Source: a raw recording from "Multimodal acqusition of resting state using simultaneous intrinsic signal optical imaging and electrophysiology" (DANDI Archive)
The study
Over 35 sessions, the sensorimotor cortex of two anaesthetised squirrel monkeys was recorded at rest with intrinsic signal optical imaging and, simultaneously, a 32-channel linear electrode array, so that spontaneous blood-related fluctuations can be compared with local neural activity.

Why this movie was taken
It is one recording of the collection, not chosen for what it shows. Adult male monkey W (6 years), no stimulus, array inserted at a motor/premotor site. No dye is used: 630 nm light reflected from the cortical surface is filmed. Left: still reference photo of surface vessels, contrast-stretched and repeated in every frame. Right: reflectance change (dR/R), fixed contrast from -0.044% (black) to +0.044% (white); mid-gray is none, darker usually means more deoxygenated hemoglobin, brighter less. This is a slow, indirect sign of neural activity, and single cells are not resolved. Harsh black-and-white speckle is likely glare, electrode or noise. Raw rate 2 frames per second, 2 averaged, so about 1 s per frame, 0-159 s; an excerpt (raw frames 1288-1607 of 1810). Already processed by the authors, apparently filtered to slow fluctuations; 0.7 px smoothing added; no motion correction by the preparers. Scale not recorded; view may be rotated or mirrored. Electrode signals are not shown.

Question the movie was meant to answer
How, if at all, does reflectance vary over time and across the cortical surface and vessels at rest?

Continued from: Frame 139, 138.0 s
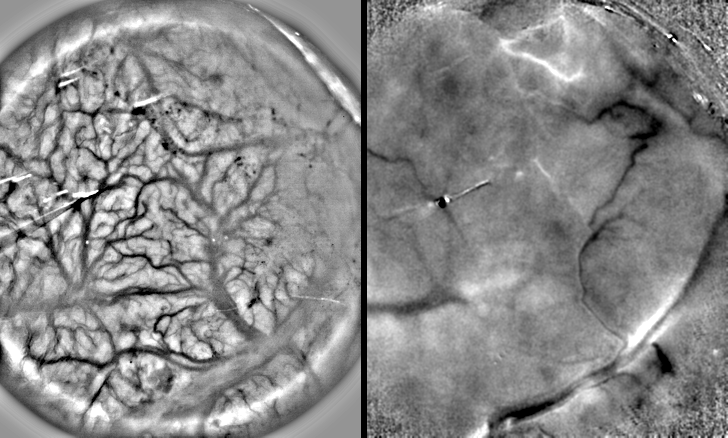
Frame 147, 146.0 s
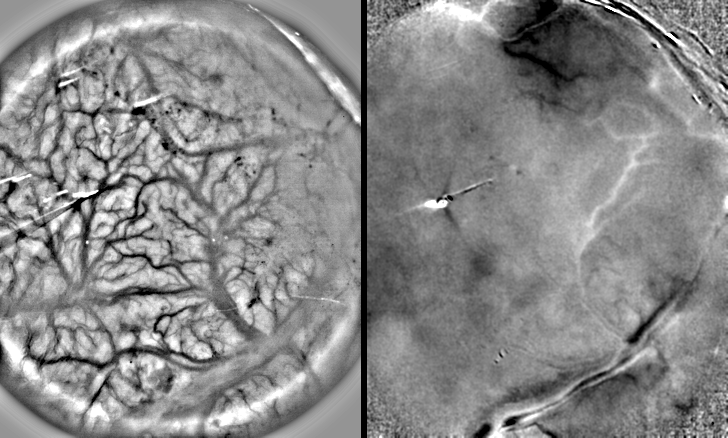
A strong deoxygenated phase gathers at the border between the far margin and the upper tree, then collapses within about 3 s. The loop and margin are darkest until 143 s, with the darkness spreading into the tissue between vessels, which suggests deoxyhemoglobin builds up in the capillary bed, probably with added blood volume. From the loop, darkness reaches into the upper tree's next branch and remains there at 145 s as the loop fades, supporting the connection or shared border I proposed. The lower course stays only a thin dark line, so little of this blood appears to be carried down it.

The dark phase ends from the bend outward: the bend reaches baseline by about 143 s, the branch at 144–145 s and the margin and loop near 146 s, opposite to clearance by inward flow. At 146 s a bright line runs from the loop to the bend. Nearly its whole length appears within a second, which is fast for transport alone, so narrowing vessels or abruptly restored inflow may contribute.

The upper tree reverses oppositely: its uppermost branch loses its bright signal by 142 s, then darkens with its tissue by 145–146 s. Below the array, the dark vessel fades as a tissue focus appears. Margin and trunk edges sharpen, but the cortex shows no matching shift.

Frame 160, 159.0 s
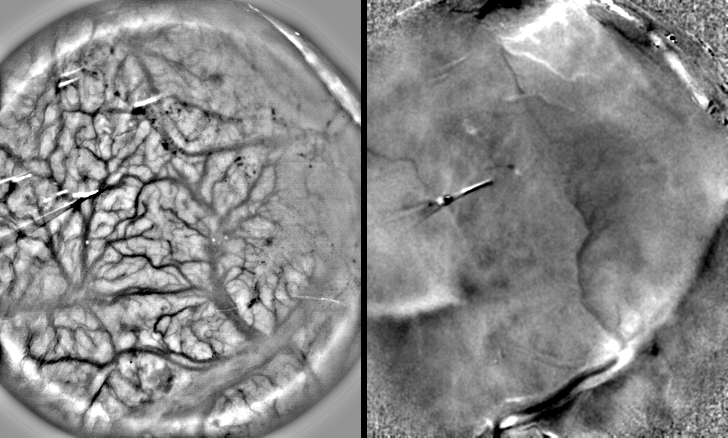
The shared vein carries one of the strongest oxygen-rich phases of the recording, then is taken over by deoxygenated inflow from another territory. The margin, loop and branch brighten intensely by 148 s and the signal now reaches the trunk, having largely stopped at the bend at 146 s, which fits downstream transport. As tissue beside the branch darkens from 150 s, a dark tributary on its other side extends to the bend by 155 s. The lower course turns dark by 157 s while the outer branch is still faintly bright, so the dominant inflow again sets its signal. By 159 s the inner branch is dark too, though widening vessels could contribute.

The upper tree repeats its tissue-before-vessel recovery: tissue clears by 153 s and the uppermost branch about 2 s later, brightening by 159 s while the stem is still slightly dark.

Below the array, the dark focus deepens until about 154 s, then partly fades as the neighbouring trunk vein brightens, probably with restored supply. At rest, oxygenation thus fluctuates slowly and territory by territory, with veins mixing the results.

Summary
In resting sensorimotor cortex, oxygen use, local blood supply and venous mixing probably together set the signal. When supply falls behind use, deoxyhemoglobin builds up in tissue and in the veins draining it; restored inflow washes it out. Arteriolar tone is the likely driver, but is not seen directly.

The shared vein's outer branch was bright at 0 s and dark by 47 s. Oxygen-rich phases filled the whole vein near 77 s, 112 s and 150 s, with the bend and lower course staying bright to 121 s; deoxygenated ones filled it near 98 s and, more weakly, at 131–138 s. On average the branch led the lower course by 2–3 s, and inward movement was clearest at 0–6 s and 109–115 s. Other phases spread or cleared outward (96–98 s, 128–131 s, 142–146 s), so transport is not the only process. The upper tree usually took the opposite phase (correlation -0.86 between its stem and the branch's inner half): bright at 99 s, dark at 121 s and bright again at 159 s. Tissue below the array formed and lost dark patches and foci, notably near 22 s, 47 s, 105 s and 154 s.

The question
Partly answered. Reflectance clearly varies at rest, with periods of roughly 10 to 100 s and no strict rhythm: mostly slower than 25 s in the lower course, near 18 s at the far margin and outer loop. It varies by vascular territory, most sharply in vessels and more broadly and usually more faintly in tissue. The 0, 47, 99, 121 and 159 s frames show the same vessels and patches on opposite sides of baseline; 109–115 s shows the signal extending down one vein. Tissue changed before vessels at 117–121 s (outer upper tree) and 127–131 s, but not as a rule: near the upper stem the vessels darkened first. The movie does not settle the cause. One wavelength cannot separate oxygenation from blood volume or calibre; in rats, vasomotion can itself run as a travelling wave along surface arteries (PMC12715225). Filtering leaves almost nothing faster than 0.1 Hz. Each frame averages to zero, so changes shared by the whole cortex are invisible and opposite phases are relative; removing a global signal is known to create or enlarge negative correlations in resting fMRI (PMC4923135). Electrode signals are not shown. Movement appears small: the cortex shows no pattern of shifted vessels, although electrode edges may move slightly.

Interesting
First, the trunk keeps parallel bright and dark streaks (47 s, 121 s, 159 s), and its two main lanes vary almost independently (correlation 0.23), whereas movement would make paired edges opposite. In the lower course, too, the fluctuating stream is narrower than the vessel in the reference photo. Poorly mixed streams from different tributaries fit, so one vein might report several territories side by side. Confidence is moderate to high. Laser speckle or a dye bolus in one tributary would test it.

Second, rounded dark and bright foci line up below the array at 99 s, then the dark ones merge by 105 s. They could be single-arteriole supply domains or functional patches. Confidence is low to moderate. Mapping penetrating arterioles with two-photon imaging, and comparing foci with stimulation maps and local spiking, would separate these.

Third, the outer loop seems to link the two trees, which otherwise often oppose each other (47 s, 138–145 s): it varies with both the far margin (correlation 0.63) and the upper tree's next branch (0.52). A connecting vein could redirect drainage, or the trees may merely share a supply border. Confidence is low. Angiography and measured flow direction in the loop during phase reversals would decide.

